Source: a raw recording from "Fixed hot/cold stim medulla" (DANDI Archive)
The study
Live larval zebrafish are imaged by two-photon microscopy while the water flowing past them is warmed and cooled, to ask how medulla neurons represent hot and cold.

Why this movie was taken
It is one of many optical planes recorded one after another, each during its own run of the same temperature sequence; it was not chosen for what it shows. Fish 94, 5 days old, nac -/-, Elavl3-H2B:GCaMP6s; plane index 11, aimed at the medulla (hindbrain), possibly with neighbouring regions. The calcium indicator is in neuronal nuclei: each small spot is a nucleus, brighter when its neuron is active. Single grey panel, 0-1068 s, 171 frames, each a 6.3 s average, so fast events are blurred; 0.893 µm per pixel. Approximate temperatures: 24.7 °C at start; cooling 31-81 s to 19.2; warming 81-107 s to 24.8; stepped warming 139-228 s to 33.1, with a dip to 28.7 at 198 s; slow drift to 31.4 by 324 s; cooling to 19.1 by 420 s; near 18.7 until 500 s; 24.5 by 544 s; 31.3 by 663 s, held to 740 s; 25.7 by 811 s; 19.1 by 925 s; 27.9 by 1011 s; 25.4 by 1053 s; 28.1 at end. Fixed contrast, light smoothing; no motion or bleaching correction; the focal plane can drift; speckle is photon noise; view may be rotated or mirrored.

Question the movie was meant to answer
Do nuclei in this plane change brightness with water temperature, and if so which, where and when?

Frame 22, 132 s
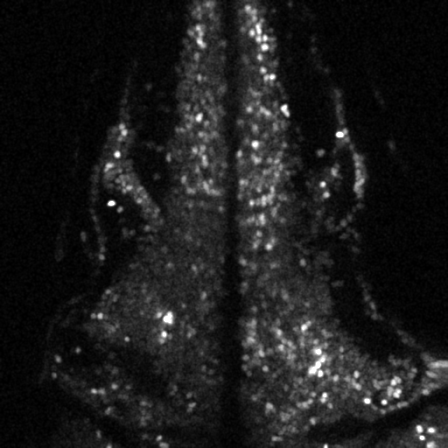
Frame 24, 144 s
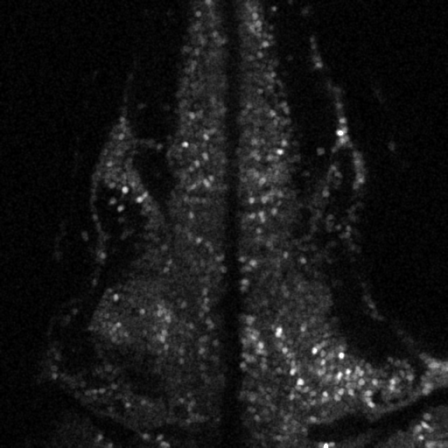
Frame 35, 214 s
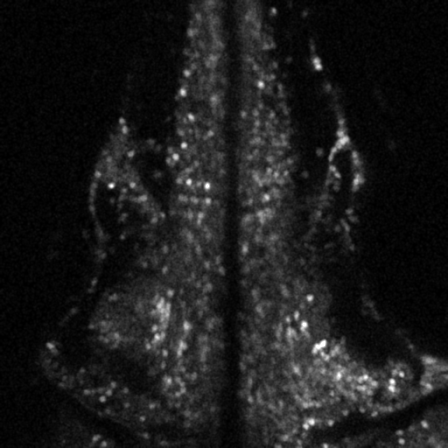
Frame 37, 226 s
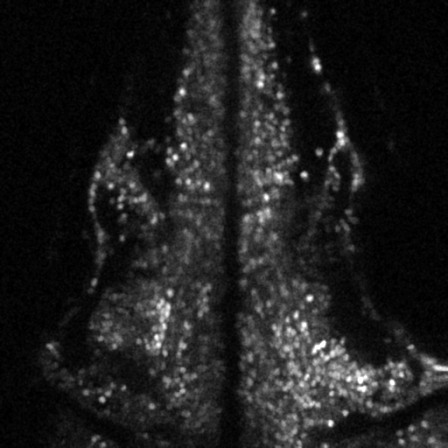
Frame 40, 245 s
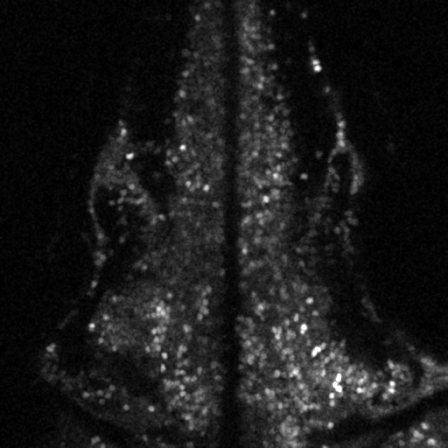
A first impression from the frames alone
The 132 s burst lights much the same constellation that is later active for over a minute at 540-609 s. Frames: the 132 s pattern closely resembles the 540-609 s pattern at many sites. These include the tight core group with one nucleus below it, the lateral cluster, the group where the narrow region widens, a bright cell on the outer edge of the narrow region, ear-side cells, and cells beyond the wide-end boundary. Both states follow rewarming from cold to about 24.5-25 °C and are bright while temperature is nearly steady. At 119 s, with similar ear tissue and similar temperature, these sites are dim, and by 144 s most are dim again. Inference: this may be a distributed internal state (arousal, swim drive or post-cold rebound) that can switch on briefly or persist, not merely a startle. It also argues against the core being tonic, because the core is dim, bright and dim at 119, 132 and 144 s. Alternative: both moments sample the same depth, reached after rewarming. That explains the shared anatomy but not easily the dim 119 s view.

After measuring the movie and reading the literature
Same hindbrain cells fire briefly, then over a minute
In one young zebrafish, 192 of the 254 hindbrain spots (mostly single cell nuclei) that brightened together for about 12 seconds after the water was rewarmed were bright again for more than a minute after a second rewarming, most simply explained, though not tested here, as one movement-related network used twice.

Whether the fish moved, and whether it held an internal state, cannot be tested here: no tail record is supplied and each frame averages 6.3 s. What can be tested is whether the same nuclei take part at 132 s and at 540-609 s. They do.

The focal plane drifts, so I first found frames of similar depth from lateral tissue, much of it ear. Frames 20-23 and 86-93 lie close together. The reader's 119 s control is a poorer match, but frames 20-21 replace it: their nuclei are visible and dim (92% of sites). At frame 22 the strongest 100 sites jump from 0.135 to 0.46 while control sites stay at 0.13. Focus and whole-field brightening are therefore excluded for the core claim.

Of 254 sites that rise in the burst, 192 rise again in the late period; of 267 unchanged sites only 15 do. The correlation is 0.83, against at most 0.34 for local shuffles; other baselines give 0.81 and 0.62. All 16 late frames resemble the burst more than any other distant frame. Core, lateral cluster, junction, outer edge and ear-side cells take part. The core group is therefore not tonic. Tissue beyond the wide-end boundary was bright beforehand and reports depth.

Several measurements limit the interpretation. The late period starts during rewarming, not at steady temperature. Its swings looked like separate bouts, but 55% of their variance follows depth, so repeated use and a held state remain open. Averaging could also merge bouts into apparent persistence. Related patterns at 170 and 352-358 s (onset r 0.52-0.57) favour a reusable movement-related population, yet other onsets correlate weakly and depth differs.

Among five other movies, fish 72 reuses its cells (146 of 201 sites at 113 s rise at 540 s; 9 of 190 unchanged sites do), but briefly both times. Two planes of fish 94 respond only after the second rewarming; plane 16 and fish 95 show nothing comparable. Post-rewarming windows hold 7 of 21 broad onsets across movies, but a warming phase holds another 7 in less time. Rebound from cold is possible, not shown.

The record reports none of this and no paper was found. The nearest one opened, PMC6134141, shows broad swim-locked hindbrain clusters with tail tracking. New here is only one fish's use of a set briefly and then for over a minute around temperature changes. Tail tracking or the raw 2.4 Hz frames would decide its cause.

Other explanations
1. A held distributed state (arousal, swim mode) that can flash or persist, beyond movement: about 20%. For: 49-81% of burst sites stay raised in all of frames 87-102, and the pattern is distinctive. Against: the same would follow from frequent movement; brief-then-prolonged use seen in 1 of 6 movies. Not separable here.
2. Post-cold rebound raising the chance of such events (can coexist with 1 or the best explanation): about 25%. For: 7 of 21 broad onsets in six movies fall in the two post-rewarming windows (1.04 and 0.85 per 100 s per movie), none at 420-500 s in the cold, and 0.08 after 632 s; fish 72 also has one at 992 s, in the third rewarming. Against: 7 of 21 fall in the 139-228 s warming (1.31 per 100 s); 2 of 5 other movies show none; the main movie has none at the third rewarming; latency differs (about 25 s after versus 10 s before the end of rewarming); three of the seven come from one run; windows chosen after viewing, so no significance claimed.
3. Depth or focus alone: under 5% for the core claim (nuclei present and dim at 20-21, control sites flat at 22-23). It does account for the tissue beyond the boundary, some of the frame 24 fall and 55% of late fluctuation variance.
4. Direct coding of temperature: about 5%; temperature is nearly flat at 132 s and other runs lack the event.
5. Laser, gain or whole-field change: under 1%; control sites flat.
PROCESSING: averaging 15 raw frames can turn several bouts into one event and hide gaps, so it could produce the apparent persistence. Smoothing and fixed contrast cannot select the same nuclei twice. Saturation is limited to some bright spots and compresses amplitude. It is one optical plane without projection, but axial drift changes which nuclei are seen; almost the whole recording was used.

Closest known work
Nearest opened: PMC6134141 (passages): hindbrain imaging with tail tracking in 5-6 day larvae; swim-locked clusters, one spanning several rhombomeres. Same: broad repeatable hindbrain sets. Differs: visually evoked, no temperature, struggles excluded. Left as new: only the description of one set used briefly then for over a minute around temperature changes, in one fish, without proof of movement or state.
PMC4841782 (passages): brain-wide maps tied to spontaneous fictive swims and turn states. Same: spontaneous locomotion recruits reproducible groups. Differs: turn direction, motor nerve recording, no thermal stimulus.
PMC12889612 (passages): brain-wide state after futile swimming; motor-related cells widely distributed. Differs: visual, with state manipulation and fictive swim readout.
PMC4244806 (passages): nuclear GCaMP3 method only.
PMC12803470 and PMC10942351 (not opened, abstracts only): hidden locomotor states; behavioural variability. Related in idea only.

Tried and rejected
Whole-frame correlation mixes drift with activity; replaced by site-level tests. Regional boxes in a check were misplaced by the sheet header and redone in a check. Frame 19 (119 s) as dim control was replaced by 20-21. Matching plane 12 to main frame 22 failed (0.43); the negative numbers printed there for plane 12 frame 98 are a display sign, its best match being main frame 1 at 0.74. Treating the late dips as separate bouts was withdrawn: 55% of their variance follows depth. A post-cold cluster of onsets was not accepted because warming is as rich. The low-activity mask also placed frames 88, 89 and 91 near 22 (0.74-0.77), with frames 20-21 at 0.73-0.77.

